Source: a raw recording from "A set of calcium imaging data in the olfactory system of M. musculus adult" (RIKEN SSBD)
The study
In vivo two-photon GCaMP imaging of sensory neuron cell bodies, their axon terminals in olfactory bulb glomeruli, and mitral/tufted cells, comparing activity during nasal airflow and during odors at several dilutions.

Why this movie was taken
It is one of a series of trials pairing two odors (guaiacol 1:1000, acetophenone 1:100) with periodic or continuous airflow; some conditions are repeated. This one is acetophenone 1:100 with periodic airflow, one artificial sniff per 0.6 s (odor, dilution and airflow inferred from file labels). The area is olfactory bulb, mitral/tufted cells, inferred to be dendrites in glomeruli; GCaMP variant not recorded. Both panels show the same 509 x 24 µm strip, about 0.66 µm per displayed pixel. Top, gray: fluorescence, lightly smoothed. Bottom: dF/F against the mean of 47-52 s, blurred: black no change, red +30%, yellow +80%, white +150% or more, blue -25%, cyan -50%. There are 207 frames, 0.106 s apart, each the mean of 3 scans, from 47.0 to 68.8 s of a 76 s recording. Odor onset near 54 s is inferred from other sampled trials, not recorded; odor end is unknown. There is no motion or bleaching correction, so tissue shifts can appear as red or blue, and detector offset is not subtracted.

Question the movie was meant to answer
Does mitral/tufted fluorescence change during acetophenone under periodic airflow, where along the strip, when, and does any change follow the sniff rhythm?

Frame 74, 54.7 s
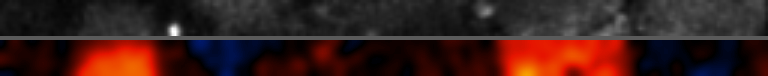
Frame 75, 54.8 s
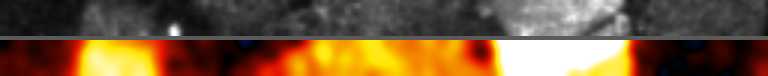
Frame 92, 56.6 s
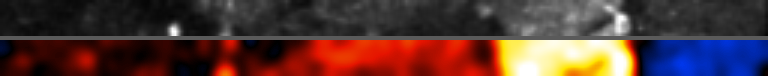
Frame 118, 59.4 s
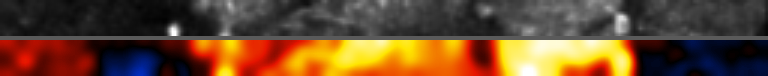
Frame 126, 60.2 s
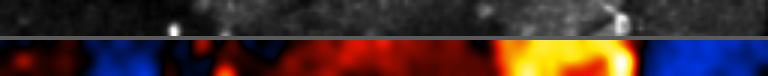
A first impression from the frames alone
One probable glomerulus goes from strong odor excitation to lasting suppression within its own borders and loses its airflow ripple. Frames: dendritic calcium reaches about 80-120% above average at 54.8 s, nears baseline by 56.6 s, has troughs below baseline from about 57.8 s, and settles 15-20% low to the end. From about 61 s the suppressed area closely matches the area excited at 54.7-54.8 s, with sharp sides. The sniff ripple it had before odor is gone, while neighbours keep rippling. The notes report the same outcome in two other acetophenone trials and in neither guaiacol trial. Knowledge: sensory neurons can enter depolarization block or deep adaptation under strong odor. Inference: early onset, rapid fading, a steady floor and loss of airflow drive together fit silenced input from a high-affinity receptor population. Lasting intraglomerular inhibition or after-hyperpolarization remain possible.

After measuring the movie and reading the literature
An odor excites, then silences, one glomerulus
In one relay station of a mouse's smell centre, acetophenone first raised output-neuron calcium strongly and then held it below resting level for about eight seconds after the odor appears to have ended, in 3 of 3 acetophenone trials and 0 of 3 trials of a second, more dilute odor.

What the claim most needs is missing: no sensory axons, glutamate, inhibitor block, odor-free trial or acetophenone dilution were available. The cause is therefore untested, and the two odors differ in dilution (1:100 against 1:1000) as well as identity.

What is seen is firm but narrow: one glomerulus-sized area in one strip, probably one mouse. At rest its dendrites carry tonic calcium and a small ripple with each artificial sniff. Acetophenone raises the signal to +98%, and it then sinks to about -17% and stays there to the end of the excerpt. This happens in 3 of 3 acetophenone trials and 0 of 3 guaiacol trials, although guaiacol also excites the area. Among 186 windows across six movies, only 10 stay below -5%, all in this area or its edge under acetophenone. Excited and suppressed areas share borders (Jaccard 0.94, 0.85, 0.85). Most ripple is lost in 2 of 2 periodic acetophenone trials and 0 of 2 guaiacol trials; a small remainder exceeds noise. With continuous airflow there was no measurable ripple to lose, yet a similar floor appears, so resting calcium falls too.

Averaging, blur and display are unlikely causes, because identical processing gives no dip under guaiacol. They do hide the true depth, and the excerpt hides recovery.

Why this glomerulus? Outside it, 96 windows had larger mean odor responses and none dipped. That speaks against a general after-effect of strong output-cell activity. But within this area, acetophenone drove a larger peak than guaiacol, so a dose threshold is as possible as odorant specificity. I favour lost sensory drive, about 45%, since mitral/tufted suppression usually accompanies reduced glutamate. Local inhibition (28%) and effects intrinsic to these output cells (15%) remain.

The first reader's depolarization block is one version of lost drive and is unproven. Wild-type sensory neurons recovered swiftly from repeated mechanical stimulation where such silencing was studied, and onset gives no sign of unusual affinity. Whether ripple during late odor is the area's own or neighbours' light cannot be settled. Ripple loss by itself is not special: the middle area shows it after guaiacol, returning to baseline but not below. Work on whether sensory input sustains resting bulb activity conflicts.

The record is silent on this and the likely source paper could not be opened. The nearest opened paper, PMC8059884, reports biphasic responses but scored suppression only to 0.5 s after odor. What remains as new is the lasting post-odor floor with loss of airflow ripple in one glomerulus.

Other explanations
(1) Lasting inhibition within the glomerulus, including presynaptic GABA-B or dopamine, about 28%. For: border match. Against: it must stay nearly constant for about 8 s. Not excluded.
(2) After-hyperpolarization or calcium clearance in the mitral/tufted cells of this glomerulus, about 15%. Against as a general rule: 96 windows outside LEFT had a larger mean odor response than LEFT under acetophenone and none dipped; response size and late level are uncorrelated (Spearman 0.03, p 0.64, 186 windows). Windows are not independent. For: within LEFT itself, the stronger response is the one followed by the dip, so a threshold in these particular cells remains possible.
(3) Receptor inhibition by acetophenone lingering in mucus, about 7%. The initial excitation argues against a pure form.
(4) Lateral inhibition from neighbours, about 4%. Guaiacol drives the middle and right areas harder with no dip here.
(5) Motion, bleaching or display artefact, about 1%.
TIMING CAUTION: ripple in LEFT at 57-60 s (0.050) would suggest sniffs still excited it during odor, which would speak against block. But neighbours predict 71-91% of the fast signal at x 82-156 in Acp11, and the ripple is largest at the left edge and falls rightward. Shared sniff timing alone also gives high prediction, so own response and overlapping light cannot be separated. The moment of silencing, between about 57.5 and 61 s, is unresolved.

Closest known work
Nearest: PMC8059884 (passages read), glutamate and calcium on mitral/tufted dendrites. Same: excitation then suppression in 3.5% of glomerulus-odor pairs (26/748, glutamate), stronger adaptation at higher concentration, calcium suppression paired with reduced glutamate. Differs: suppression was scored only from odor onset to 0.5 s after odor. What is left as new: a flat sub-baseline floor lasting about 8 s after odor, with loss of airflow ripple, in one glomerulus.
PMC7198493 (passages read): OMP-knockout sensory neurons burst and then fall silent, including to mechanical puffs, with suppression of about 4.7 s. Differs: slices and knockout; wild-type cells recovered swiftly.
PMC4585128 (passages read): glomerular responses reduced for minutes after 30 s odor, attributed to peripheral adaptation. Differs: tests later odor responses, not resting level or airflow ripple.
PMC13116878 (passages read): basal glomerular calcium depends on sensory firing and airflow. Differs: no short-odor silencing in the passages read.
PMC3166066 (passages read): rat nerve block leaves spontaneous firing unchanged; counter-evidence.
PMC5890244 (passages read): acetophenone is an M72 ligand; the receptor here is unknown.
PMC11908152 (searched passages): non-monotonic mitral/tufted glomeruli. PMC7335155 (passages read): antagonism in odor mixtures.

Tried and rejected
Could processing produce it? Averaging 3 scans gives 0.106 s frames, enough for a 0.6 s rhythm, and the 4 µm blur is small against an area about 50 µm wide, though it softens borders. The same ROI and processing give no dip in 3 of 3 guaiacol movies. Only 47.0-68.8 s is shown, so recovery is unseen, and the 24 µm strip cannot show the whole glomerulus. Gray and colour panels agree in sign and time. No repeated frames. White saturation 0.04% of pixels; black clipping 1.2% of LEFT pixels late. The gray -61% depends on the display black level.
Drift or focus: bright spot moves 0.5 px, intensity ratio 1.02. In guaiacol trials a second landmark moves 2-4 px, so those trials are not motion-free, but LEFT does not dip there.
Bleaching: neighbours end at or above baseline; base LEFT/farR is 0.252, 0.250, 0.246 (Acp 10-12), 0.288 (Gua13), 0.249, 0.240 (Gua15, 16). Gua13 is an outlier I cannot explain; trial order is assumed from file numbers.
Against my reading: the middle area also loses ripple after guaiacol in 2 of 2 periodic trials (0.0385 to 0.0086; 0.0432 to 0.0066) without going below rest, so ripple loss is not special. Response size elsewhere does not predict the dip, but within LEFT the larger response is the one that dips.
Not possible here: odor-free trial, acetophenone dilutions, guaiacol at matched drive, axon or glutamate imaging, recovery beyond 68.8 s.

